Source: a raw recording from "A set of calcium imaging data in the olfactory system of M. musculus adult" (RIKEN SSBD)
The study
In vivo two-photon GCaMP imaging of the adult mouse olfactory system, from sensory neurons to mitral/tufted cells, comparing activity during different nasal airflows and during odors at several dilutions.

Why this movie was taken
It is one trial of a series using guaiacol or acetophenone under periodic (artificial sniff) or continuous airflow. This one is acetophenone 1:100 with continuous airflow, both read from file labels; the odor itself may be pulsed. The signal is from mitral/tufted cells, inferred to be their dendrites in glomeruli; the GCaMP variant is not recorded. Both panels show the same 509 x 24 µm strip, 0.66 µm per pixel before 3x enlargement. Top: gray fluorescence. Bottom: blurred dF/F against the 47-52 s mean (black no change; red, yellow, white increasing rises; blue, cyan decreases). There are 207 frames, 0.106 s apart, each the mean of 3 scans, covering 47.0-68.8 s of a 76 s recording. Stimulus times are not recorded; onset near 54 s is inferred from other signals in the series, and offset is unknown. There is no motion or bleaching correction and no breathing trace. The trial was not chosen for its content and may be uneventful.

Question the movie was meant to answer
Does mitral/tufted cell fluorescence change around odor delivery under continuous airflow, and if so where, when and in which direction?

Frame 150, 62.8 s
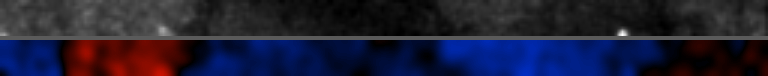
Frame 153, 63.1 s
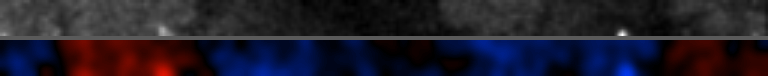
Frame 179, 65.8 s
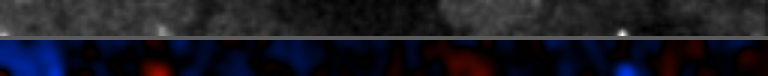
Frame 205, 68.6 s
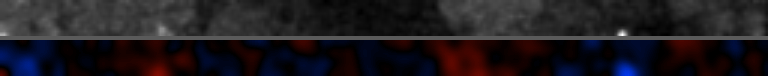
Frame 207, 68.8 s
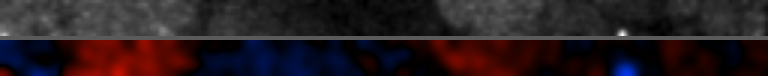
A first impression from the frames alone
One presumed glomerulus reactivates alone for seconds after the shared odor pulses end. Seen: from about 61.7 s this territory rises about 16% across its width while the first responder is at its lowest. It stays raised to about 64.5 s, lapses near 64.9 and 65.8 s, and rises again near 65.4, 66.3, 67.1, 67.6 and 68.8 s, stopping at the same borders each time. The events do not keep the 0.6 s rhythm. From the notes: a repeat acetophenone trial shows a weaker version and a guaiacol trial does not. Inference: lingering odor on sensitive receptors, an odor-off response, or release from inhibition while neighbors are suppressed. The background does not predict a glomerulus-specific after-response.

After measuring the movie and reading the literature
One smell unit stays active after odor ends
In both of two acetophenone trials, one presumed glomerulus in a mouse's olfactory bulb returned to its resting level when the odor pulses ended and then became more active for several seconds while its strongly driven neighbors were suppressed; in four of four guaiacol trials it was suppressed instead, but guaiacol was used at a lower concentration.

The cause of this after-response is untested: there is no blank, no matched concentration and no receptor imaging. What is seen comes from one territory in two acetophenone and four guaiacol trials.

Mitral and tufted cell dendrites gather in glomeruli, each served by one receptor type. In this strip a pulsed acetophenone response, carrying a 0.6 s rhythm despite continuous airflow, runs from about 54.4 to 60.3 s. Territory B then falls to baseline (-0.05 at 61.1 s), waits about half a second and climbs from 61.7 s to nearly +40%. It averages +26% to 64.5 s and +13% afterwards. Comparable pre-odor windows never exceed +2%. The rise fills B and stops at its borders while strongly driven neighbors sit 14-29% below baseline. The dip before the rise argues against slow indicator decay.

The repeat shows the same sequence and onset at +16% (2 of 2). In 4 of 4 guaiacol trials B is 26-38% below baseline, although guaiacol drives it harder. Acetophenone was used at 1:100 and guaiacol at 1:1000, so identity, concentration and clearance are not separated.

Several results narrow the reader's claim. Another territory, R, is also slightly raised, and D is raised after 65 s. In the two periodic-airflow guaiacol trials D and E are themselves raised after odor, rhythmically with the airflow, so post-odor elevation is not peculiar to B. The separate 'events' are fluctuations that exist before odor as well, about 1.5 times larger on a raised mean, and not time-locked.

Some focus or tissue change is likely: a bright spot dims 5-7% and B's texture alters. But simulated shifts change B by 2.3% at most, and B does not track the spot. Averaging, blur and gamma cannot make one territory rise while others fall.

I favor a bulb-circuit after-response (about 0.5), with lingering odor the main rival (about 0.35). Silence of D and E is not sufficient: in the two airflow-matched guaiacol trials they are as deeply suppressed and B stays down. Lingering odor must explain B's pause at baseline and why earlier responders are silent; brief inhibition could mask it.

The likely source paper could not be opened. PMC13066794 reports odor-specific OFF activity in mouse glomerular dendrites lasting many seconds, acetophenone included, usually inverted relative to ON. What remains is one glomerulus excited both during and after one odor: a new case of a known phenomenon.

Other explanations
1. Lingering acetophenone acting on B's receptors (about 0.35). For: stimulus-specific, tenfold different dilution; glutamate input to these dendrites can return slowly after offset (PMC8059884); weak 0.6 s power and A-B correlation in 105. Against: B stays near baseline for about 0.6 s before rising, and D and E, which respond about 0.1 s earlier in both acetophenone trials, are suppressed. Drive masked first by brief inhibition is not excluded.

2. Receptor-level offset or unblocking (about 0.07). Untested; needs axon imaging.

3. Spontaneous or breathing-state change (about 0.05). For: fluctuations resemble pre-odor ones; R is slightly raised too. Against: same 61.7 s onset in 2 of 2; pre-odor 2.8 s windows never exceed +0.022.

4. Motion, focus or processing (about 0.03). For: B's pattern correlation falls from 0.998 to 0.926, fine contrast rises 0.07 to 0.09, and a bright reference spot dims 5-7% and stays dim, so some focus or tissue change is likely. Against: measured in-plane shift of B is at most 0.35 enlarged pixel (<0.1 µm); simulated shifts up to 4-6 pixels change B by only -2.3% to +1.0% in all six movies; B does not track the spot (r 0.15, 0.07); the spot dims more in guaiacol trial 109 where B falls. Guaiacol trials drift more (2-3 pixels registered), so the size of their suppression is less secure. Averaging 3 scans, blur, excerpting and gamma act alike on all territories and cannot make one rise while others fall; gamma and the unsubtracted offset alter size only. No pixel in B is saturated after odor or at zero.

5. Slow indicator decay: rejected as main cause by the trough then rise; the spot near column 162 decays slowly but every sixth of B rises.

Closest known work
Nearest: PMC13066794 (opened): two-photon imaging of mitral/tufted dendrites per glomerulus in mice, acetophenone included. ON and OFF patterns are anticorrelated and odor-specific post-odor activity lasts many seconds. Same: glomerulus- and odor-specific post-odor activity beside suppressed ON responders. Left as new: one glomerulus that is excited both during and after one odor and suppressed after another that drives it harder; the paper's anticorrelation is a population statement and does not exclude such cases.

PMC4219419 (opened): mitral cells occasionally show off-responses; none in almost 1000 external tufted cell-odor pairs. Single somata.

PMC3578271 (opened): OFF responses in juxtaglomerular neurons, tied to offset by varying stimulus duration; a different cell class.

PMC8059884 (opened): glutamate input onto mitral/tufted dendrites includes prolonged increases returning slowly after offset; supports the lingering-drive rival.

PMC6397952 (opened; abstract): ON/OFF-like mitral/tufted selectivity to concentration steps.

PMC5719977 (opened): adaptation to continuous odor; no match in the passages seen.

PMC3761593, Patterson et al. 2013, 'persist as an odor afterimage' (title seen in a reference list; not openable): likely the same phenomenon in general form.

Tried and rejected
Registration for motion (a check failed on a software argument) and simulated shifts: cannot make the rise. Reference spot and fine contrast as focus proxies: some change is present but does not track B. Row and column splits, saturation check. Gamma sensitivity: size only. Sliding pre-odor windows as a null. Spectra for a 0.6 s rhythm: strong during odor as positive control, weak in 105 and absent in 106 afterwards. Time-locking of events between trials: none. Half-territory correlation: fluctuations real but present before odor. Onset latency as a rough sensitivity proxy. My earlier blanket statement that D and E are equally suppressed after guaiacol was narrowed: true only in 109 and 110.

